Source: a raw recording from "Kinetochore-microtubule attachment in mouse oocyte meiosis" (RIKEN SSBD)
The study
The authors ask how the stability of kinetochore-microtubule attachments is regulated in space and time during meiosis I in mouse oocytes, including the roles of chromosome (bivalent) stretching, Aurora B/C kinase and PP2A-B56 phosphatase.

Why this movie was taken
It is one of several recordings of oocytes expressing an outer and an inner kinetochore marker, made over different periods of meiosis. The folder name says the first 5 h of meiosis I; the stage at the first frame is not recorded. No drug or other perturbation is stated. "Nuf" in the file name is unexplained; it may mean that Nuf2 was co-expressed. Left panel: confocal fluorescence, Hec1-mEGFP (green, outer kinetochore) and tdTomato-CENP-C (magenta, inner kinetochore), a maximum projection of 17 planes 1.5 µm apart, so depth is lost. Right panel: transmitted light, middle plane only. 0.060 µm per pixel, 27 µm field; 16 frames about 19.5 min apart, 0 to 292.1 min; 4 frames are missing and black. Images are smoothed, gamma 0.8, with fixed contrast per channel, so a weak channel can show mostly background; bleaching is uncorrected. Jumps of the whole field are probably re-centring.

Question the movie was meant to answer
Where are the outer and inner kinetochore markers, and how do their positions relative to each other and their arrangement in the oocyte change, if at all, over this period?

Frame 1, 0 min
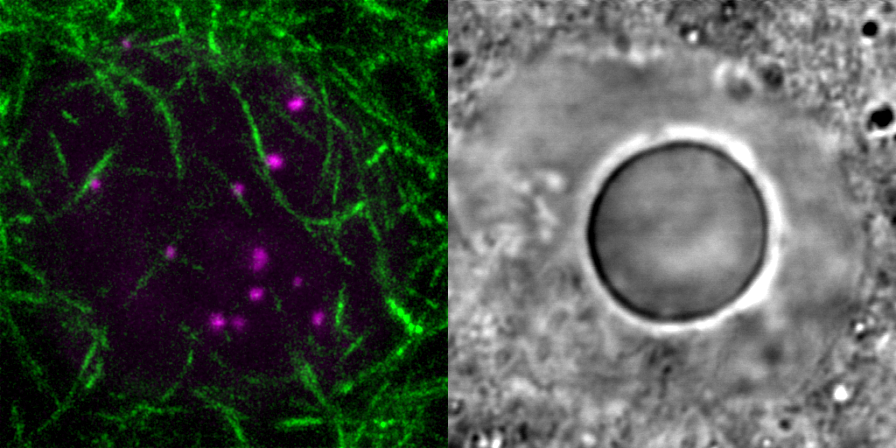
This mouse oocyte is still arrested in prophase I. Its nucleus (germinal vesicle) is intact and almost fills the field, enclosing one large spherical nucleolus about 11 µm across, while granular cytoplasm begins only at the edges. Inside, homologous chromosomes are paired as bivalents. Each should eventually present two opposed kinetochores to a spindle, which mouse oocytes build without centrosomes after the nuclear envelope breaks down. CENP-C marks the inner kinetochore on centromeric chromatin; Hec1, part of the Ndc80 complex, is the outer component that grips microtubules.

The two layers are not yet assembled together. CENP-C already forms about a dozen foci, many over or beside the nucleolus, where mouse centromeres commonly gather. Some foci probably contain several centromeres, or lie outside the imaged depth, since 20 bivalents are expected.

Hec1 is instead on long, curved filaments, densest in the cytoplasm around the nucleus. These are probably microtubules decorated by excess Hec1, perhaps helped by co-expressed Nuf2, though no microtubule marker confirms this. Filaments crossing the nucleus probably lie above or below it, so their contact with CENP-C foci is no evidence of attachment. The movie can now test when Hec1 reaches kinetochores, and how the paired kinetochores then separate and align.

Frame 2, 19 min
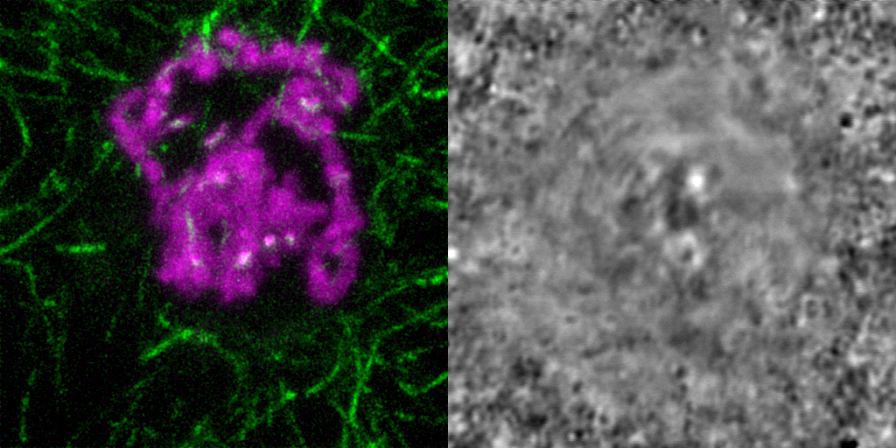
The oocyte has left prophase arrest. Its nucleolus has disassembled and the distinct nuclear outline is gone, leaving a granule-poor region, so nuclear envelope breakdown came within these 19 min. This places the recording at the very start of meiosis I.

CENP-C now coats whole chromosomes, revealing condensed bivalents gathered in a lumpy ring and cluster roughly 15 µm across. The faint nucleoplasmic haze has vanished. Dilution into the much larger cytoplasm would be enough to remove it, so its loss does not prove binding; the new chromatin signal shows more directly that soluble CENP-C, from the nucleus, the cytoplasm or both, has probably loaded onto chromosomes. Cdk1 activation could drive this; in other cells, Cdk1 phosphorylation strengthens CENP-C's binding to centromeric nucleosomes, although that would not explain the arms. The arm signal probably reflects excess tagged protein, so only the brighter spots are likely inner kinetochores.

Hec1 overlaps several of those spots, the first sign that outer kinetochores are assembling now that cytoplasmic Hec1 can reach them. In other mouse oocytes, Hec1 reaches kinetochores within about 1 h of breakdown [PMC12214816]. Other Hec1 remains on filaments, some crossing the chromosomes in projection, so attachment is unproven. No bipolar spindle or alignment is visible.

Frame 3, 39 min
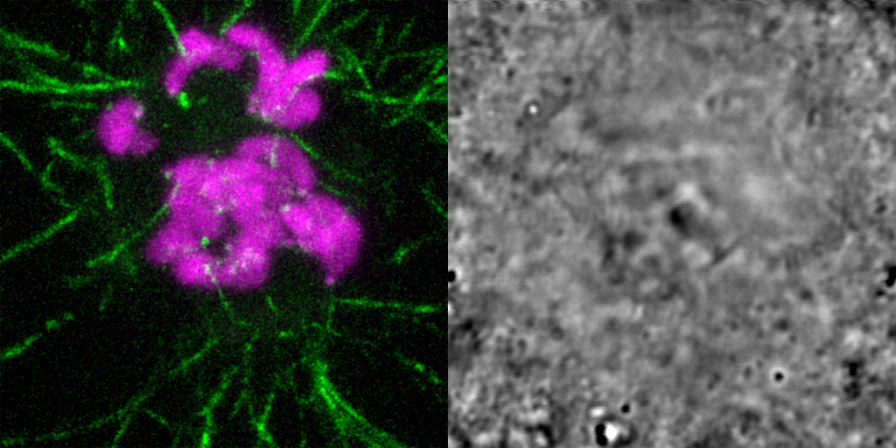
The bivalents are still compacting and have not yet come under a bipolar spindle's control. Chromatin that lay in thin, beaded strands at 19 min is now in thick, smooth, rounded bodies, and the ring has broken into a large cluster, a curved upper group and one isolated body, probably a single bivalent. Condensin-driven shortening probably explains the new shape, while loss of the nuclear envelope and nucleolus would free the groups to drift apart.

CENP-C still coats entire chromosomes, more strongly than before, so inner kinetochores are harder to pick out. Small Hec1 spots lie on or at the edges of several bivalents, consistent with outer kinetochore assembly, but they form no clear opposed pairs. Two bright Hec1 spots with little CENP-C could be filament ends or aggregates.

Hec1 is also gathering around the chromosomes. Besides the filaments, a diffuse Hec1 haze now fills the chromosome region and fades toward the surrounding cytoplasm; it was not concentrated there at 19 min. It is probably an early mass of microtubules binding Hec1, since mouse oocytes first build an apolar, ball-shaped spindle [PMC12214816]. The filaments have become more radial, many pointing toward the chromosomes, perhaps helped by chromosomal RanGTP. Neither a bipolar axis nor attachment is evident.

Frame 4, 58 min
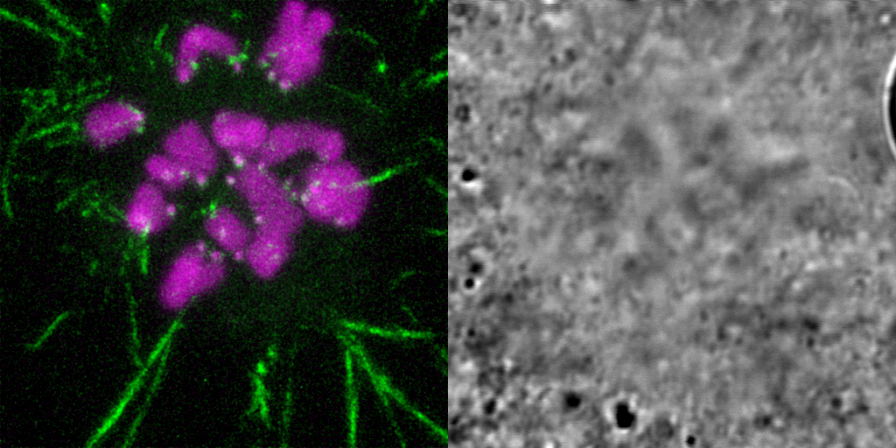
The bivalents have now individualised, and their kinetochores stand out as two-layered structures. The large cluster of 39 min has resolved into mostly separate, compact ovoid bodies, some still touching in projection, and the upper curved group has split in two. Continued condensation probably separates them, perhaps with outward pushing by microtubules.

Small CENP-C foci now project from chromosome surfaces, many with Hec1 on or beside them, so outer kinetochore assembly is clearer than before. Mouse centromeres lie near chromosome ends, which helps them protrude. Many face the gaps inside the group. In other mouse oocytes, chromosomes move onto the surface of an apolar spherical spindle [PMC12457643], which would leave kinetochores facing inward. That may be starting here: diffuse Hec1 fills a rounded zone that contains the bivalents and the spaces between them, clearly brighter than the cytoplasm about 12 µm away. This is what a ball of Hec1-binding microtubules would look like, though no microtubule marker confirms it.

Outside, the Hec1 filaments are sparser and more bundled, some fanning from a common point, possibly an acentriolar microtubule-organising centre. One bundle overlaps a bivalent, but projection leaves attachment unproven. No opposed kinetochore stretching or bipolar axis is evident.

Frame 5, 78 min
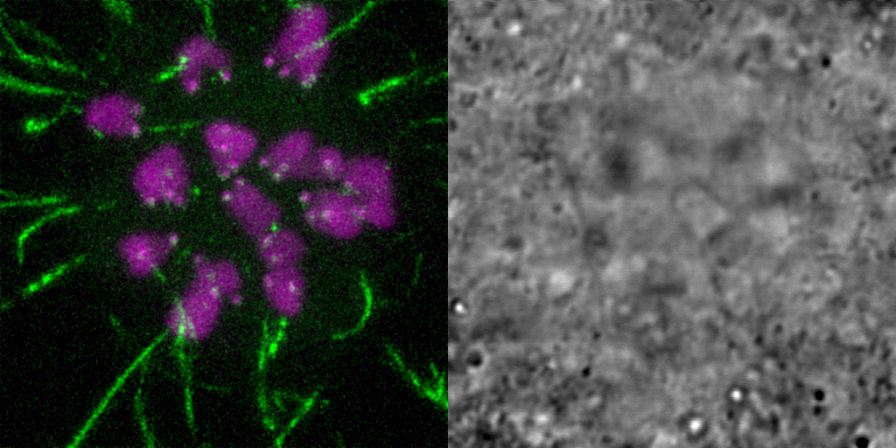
The bivalents are spreading apart, and their kinetochores are becoming distinct from the chromosome bodies, but no spindle axis has formed. Several bodies that touched at 58 min now have clear gaps between them, while others still overlap in projection. Outward pushing by microtubules, as in other mouse oocytes, could explain this, together with continued compaction.

CENP-C foci capped or accompanied by Hec1 now stand out as small knobs. Many still face the group's interior: the upper arched bivalent points both tips inward, and one body on the left tapers to an inward kinetochore. That taper suggests a local pull, though shape alone cannot prove it. CENP-C on the arms has dimmed by roughly 30% since 58 min, while the foci rise no less above their surroundings. Bleaching alone should dim both, so CENP-C is probably starting to leave the arms.

Long Hec1 filaments still radiate around the group and mostly stop at its edge, but the interior is filled by the diffuse Hec1 seen before, consistent with a central microtubule mass. Some filaments overlap the outer sides of bivalents, away from most visible kinetochores, which argues against these bundles being the main kinetochore attachments. Sister and homologous kinetochores cannot yet be paired reliably, so stretching remains unmeasurable.

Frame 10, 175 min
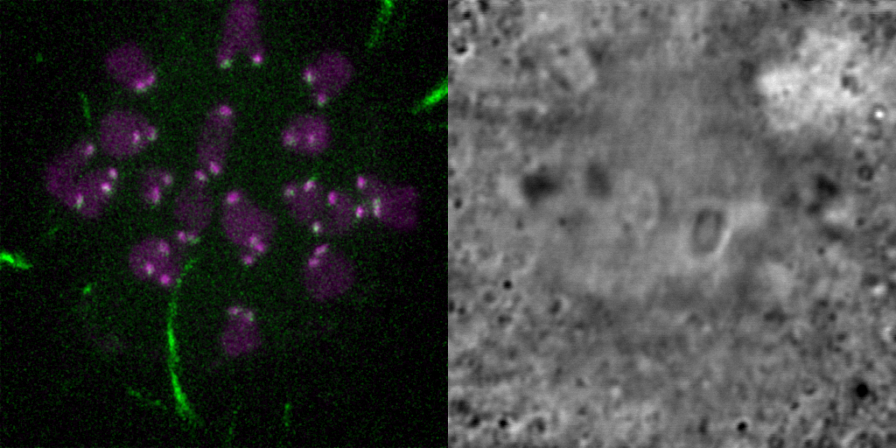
The kinetochores are now clearly oriented relative to a shared centre, while the bivalents remain unaligned. During the 97 unrecorded minutes, the bivalents dispersed into a loose ring with a few inside it. Many outer bivalents turn CENP-C foci, usually accompanied by Hec1, inward and their arms outward. Diffuse Hec1 fills a rounded, granule-poor region about 20 µm wide beneath them, which strengthens the idea of a microtubule ball or early spindle, although microtubules are unmarked.

Several central bivalents show foci near opposite ends, roughly 3.5 µm apart in projection. They may be coming under bipolar tension, but neither bi-orientation nor stable attachment is proven. Two of them are nearly parallel and a third is tilted about 40 degrees away, so no common axis is established.

CENP-C now marks kinetochores far more selectively. Arm signal has dropped about fourfold since 78 min while the foci stay almost as bright, so foci rise from about twice to about nine times the arms. Bleaching alone would dim both, so CENP-C has probably left the arms while the kinetochore pool is kept or renewed. Most cytoplasmic Hec1 filaments are gone from the field, perhaps through disassembly or incorporation into the spindle; one survivor ends near a kinetochore in projection.

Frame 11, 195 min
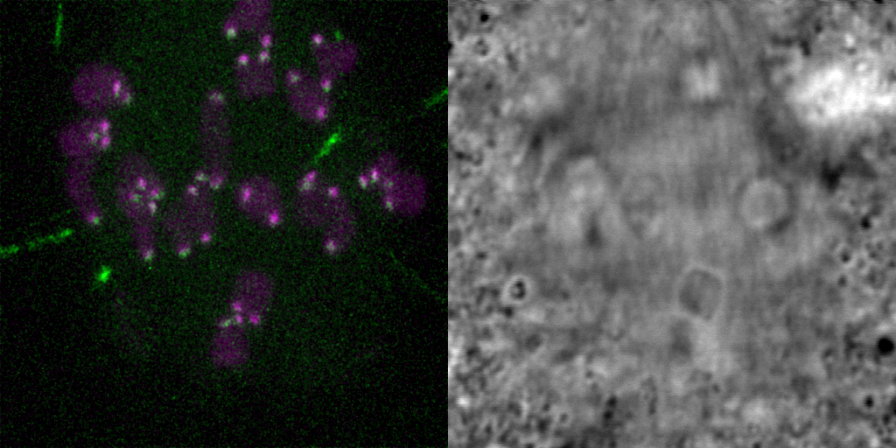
A shared bipolar axis is probably emerging, and more bivalents are being stretched along it. At 175 min the central bivalents did not share one direction; now several in the middle of the group have kinetochores at opposite ends and lie roughly parallel. The longest central one, a thin, faint body, spans about 5 µm between its CENP-C foci, against roughly 3.5 µm before, though its identity across frames is uncertain. A second thin bivalent, at the left edge, spans about as much. Opposed microtubule pulling on homologs still joined by chiasmata would explain this, but it does not show that attachments are stable.

Faint streaks run along the same axis through the granule-poor region, consistent with spindle fibres. Some stretched bivalents form a loose band across it, but this is little evidence of congression: others lie up to about 8 µm off it on either side, and the whole group is no narrower along the axis than at 175 min. Bivalents at the band's ends still cluster their kinetochores toward the interior. In other mouse oocytes, inner bivalents also stretch before outer ones [PMC12457643]. Hec1 remains beside most CENP-C foci and as a diffuse haze through the spindle region, while the long filament that ended near a kinetochore is gone and only a few fragments persist.

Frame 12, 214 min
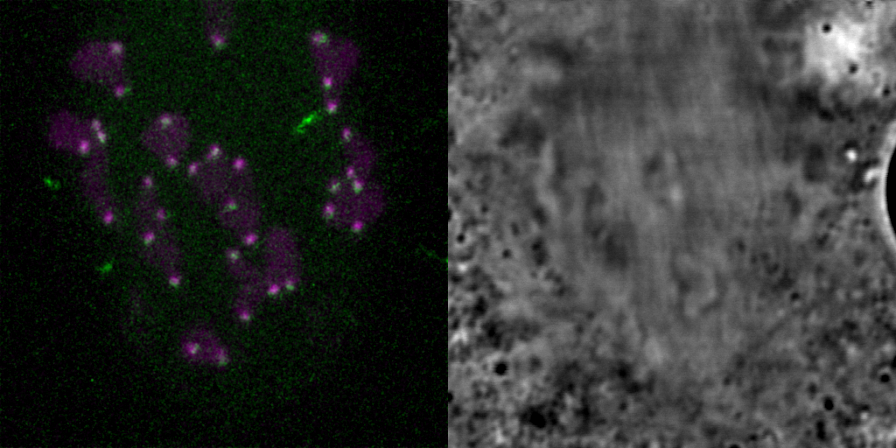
The spindle is becoming bipolar, and bi-orientation is running ahead of congression. Fine parallel streaks run through most of the granule-poor region, probably bundled microtubules. The diffuse Hec1 zone has changed shape with them, narrowing from about 20 to 17 µm with nearly parallel sides and a tapered lower end, as expected when a microtubule ball elongates into a barrel; its upper end lies outside the field. More bivalents have their kinetochores spread along that direction. Foci that were clustered at 195 min have separated, as expected if homologous kinetochores are being drawn towards opposite poles. The thin bivalent at the left edge spans over 5 µm, as it did at 195 min, suggesting sustained tension. Several outer bivalents hold their kinetochores on the inner side with arms bulging outward, consistent with sitting on the spindle surface.

The bivalents have not tightened into a plate: central ones lie staggered along the axis, and the group spans more than 18 µm along it. One central bivalent keeps two foci at the same end, and the lowest has its foci across the axis, so correction of attachments is probably continuing. Hec1 stays beside most CENP-C foci, while its filaments are down to short fragments.

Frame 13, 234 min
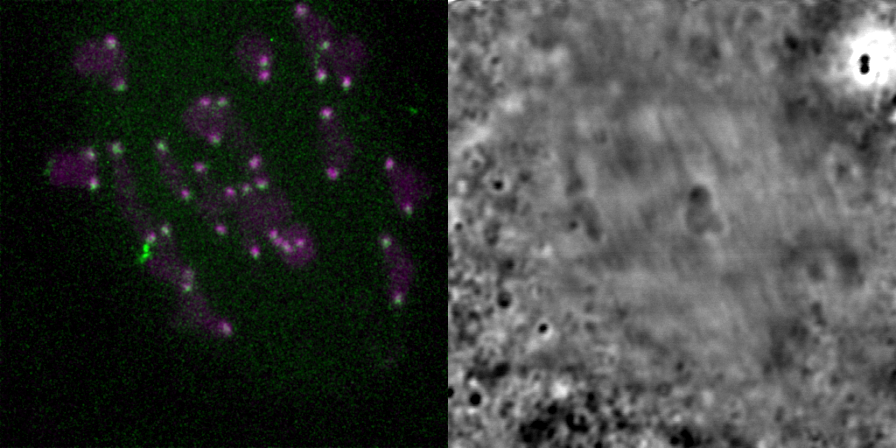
More bivalents are being stretched along the spindle axis, but they still have not congressed. The clustered kinetochores on the right at 214 min have resolved into two bivalents, each with foci at opposite ends about 3 to 3.5 µm apart. The lowest bivalent, earlier lying across the axis, now also seems to lie along it, though its identity is uncertain. The long bivalent on the left still spans nearly 6 µm, consistent with sustained tension.

Spindle streaks and many kinetochore axes now tilt the same way, suggesting that the spindle has turned in projection with its chromosomes. A dark body in the middle plane matches a central bivalent, so some chromosomes probably lie within the spindle, not only on its surface.

Staggered positions persist. Some bivalents still group their foci at one side or end, which may reflect unfinished attachment correction or projection. Hec1 remains beside most CENP-C foci; one bright fragment overlaps a left kinetochore, without proving contact.

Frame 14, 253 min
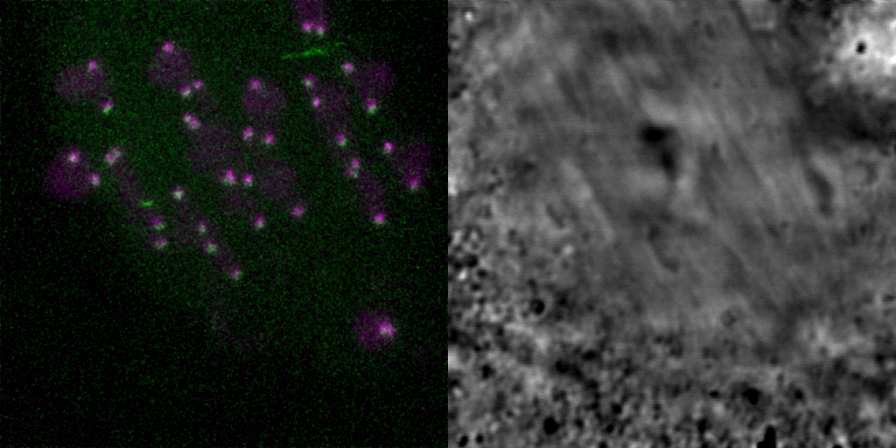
Bi-orientation has spread through most of the group. The tight knot of kinetochores on a lower central bivalent at 234 min is no longer visible. Most bivalents now have CENP-C foci at opposite ends, roughly 2.5 to 4 µm apart, with axes parallel to sharper spindle streaks. The long bivalent on the left still spans just over 5 µm. Many ends show two neighbouring foci, probably sister kinetochores, which normally face the same pole in meiosis I. More bivalents are therefore probably under tension, although stability cannot be read from stretch alone.

The main group looks more compact along the spindle axis, about 18 µm against 21 µm, but one bivalent is cut by the field edge and staggered rows are not yet a plate. One rounded bivalent lies alone, about 6 µm beyond the others along that axis and at the margin of the diffuse Hec1 zone. Its visible foci sit together on one side, suggesting it is unstretched and near a pole. It may have come from outside the imaged volume.

Hec1 remains beside most CENP-C foci, and its side now fits the spindle: once a constant shift between the two channels is removed, opposed Hec1 spots lie on average about 50 nm farther apart than their CENP-C spots, placing the outer layer poleward as expected. A new filament near the upper bivalents and a short fragment on the left show that its cytoplasmic form persists, without proving attachment.

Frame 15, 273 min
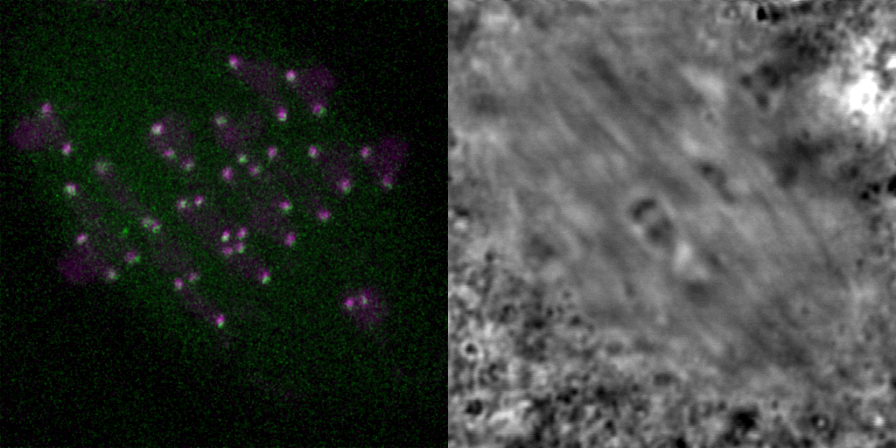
The spindle keeps most bivalents bi-oriented and stretched, but still has not gathered them into a plate. Streaks and kinetochore axes have turned together by roughly 10 to 15 degrees, so the chromosomes are moving with the spindle as one structure. Most CENP-C foci still lie at opposite ends of their bivalents, about 2.5 to 4.5 µm apart, with one left pair perhaps wider. Staggered rows persist along the axis, so the compaction suggested at 253 min has not become alignment.

The isolated bivalent appears slightly nearer the group, and its clustered kinetochores now face the spindle middle with its body trailing. This could reflect transport along spindle microtubules or attachment mainly towards the far pole; turning in projection is also possible. It shows no sign of bi-orientation.

Four foci now crowd together near the centre, probably where neighbouring bivalent ends overlap. Hec1 remains beside nearly every CENP-C focus, while the upper filament is gone, showing how transient these structures are.

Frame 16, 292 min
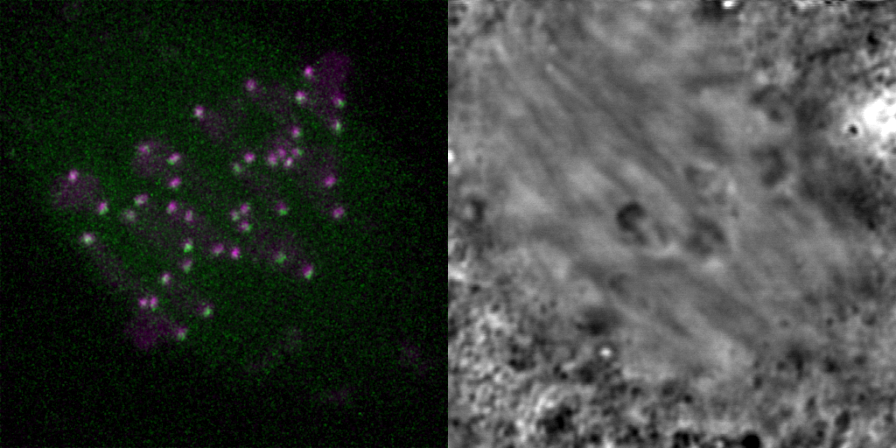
The bivalents are gathering toward the spindle middle, the best sign of congression so far. Their spread along the spindle axis falls from roughly 18 to 15 µm, excluding the isolated bivalent, while their width across it stays near 16 to 17 µm. They now form a broad oblique band across the spindle streaks, but still not a tight plate. Balanced pulling on bi-oriented kinetochores and motor-driven pushing on arms could produce this; because it rests on one interval and tilt can foreshorten the group, it remains provisional.

The isolated bivalent is no longer visible outside the group. It may have joined, or left the imaged volume. Faint, Hec1-poor CENP-C patches lie near both ends of the spindle, one close to where that bivalent was, but similar weak patches were present earlier, so they are probably separate material at the spindle ends. The long left bivalent still appears to span about 5 µm, while edge bivalents keep their arms outward.

Hec1 remains beside most CENP-C foci, with opposed Hec1 spots about 40 nm wider apart than CENP-C on average, and no clear filaments are left. Diffuse Hec1 outlines an oblique spindle at least 24 µm long and about 18 µm wide. No segregation is visible: over these five hours, Hec1 has gone from cytoplasmic filaments to kinetochores and a spindle-wide pool, and bi-orientation has preceded alignment.

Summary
As this mouse oocyte enters meiosis I, it builds two-layered kinetochores on paired homologs, and an acentrosomal spindle then probably orients and stretches those bivalents. At 0 min the nucleus is intact: CENP-C marks about a dozen centromeric foci, while Hec1 lies on filaments around the nucleus. By 19 min the nuclear envelope has broken down, CENP-C coats condensed chromosomes, and Hec1 begins to appear at kinetochores. Between 39 and 78 min the bivalents individualise, CENP-C foci with Hec1 project from them, many facing the group's interior, and diffuse Hec1 fills the chromosome region, probably marking an early microtubule ball.

After a gap in the recording, the bivalents at 175 min form a loose ring with mostly inward-facing kinetochores on this rounded Hec1 zone. A shared axis emerges at 195 min, and by 214 min the Hec1 zone has narrowed to a barrel. By 253 min most bivalents have kinetochores at opposite ends along spindle streaks, suggesting bi-orientation under tension. At 292 min they form a broad band, but not a tight plate. No segregation is seen.

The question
The movie answers this largely. CENP-C foci go from scattered in the nucleus (0 min), to interior-facing (58–175 min), to opposite bivalent ends along a common axis (195–292 min). Hec1 moves from mainly filaments (0 min) to small spots beside CENP-C (19–58 min), and stays beside most foci to the end; a second, diffuse pool follows the spindle.

Within kinetochores, a constant shift of about 100–150 nm between channels hides most of the offset in single foci. Averaged over opposed pairs, Hec1 spots lie about 40–50 nm farther apart than CENP-C spots at 253–292 min, so the outer layer faces the poles; another oocyte at about 5 h shows 50–100 nm. No offset is detected at 175–234 min, but pairing is poorer there and the error is about 30 nm, so a real increase is possible, not proven. Attachment stability cannot be read. The missing frames between 78 and 175 min hide the first orientation, and final congression is provisional.

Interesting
First, Hec1 filaments fill the cytoplasm before nuclear breakdown, become sparse and bundled by 58 min, and are almost gone by 292 min, while diffuse Hec1 gathers around the chromosomes from 39 min and takes a spindle shape. The filaments could be microtubules bundled by excess Hec1, or Hec1–Nuf2 polymers. I am certain of the pattern, and three other oocytes also lose filaments, but identity is open. A tubulin marker, nocodazole and lower expression would separate these possibilities.

Second, CENP-C coats whole chromosomes from 19 min, then fades from the arms while foci stay bright: foci go from about twice the arms at 78 min to nine or ten times from 175 min, and another oocyte shows the same rise more gradually. Bleaching alone cannot do this. I am sure of the pattern, but excess tagged protein may cause the arm binding. Endogenous CENP-C staining, lower expression and photobleaching recovery would test this.

Third, a left-hand bivalent appears to span 5–6 µm from 195 min onward, while most span about 2.5–4.5 µm, before any plate forms. Uneven pulling or chiasma position could explain this. Its identity across frames is uncertain. Three-dimensional tracking at shorter intervals, with crossover mapping, would help.

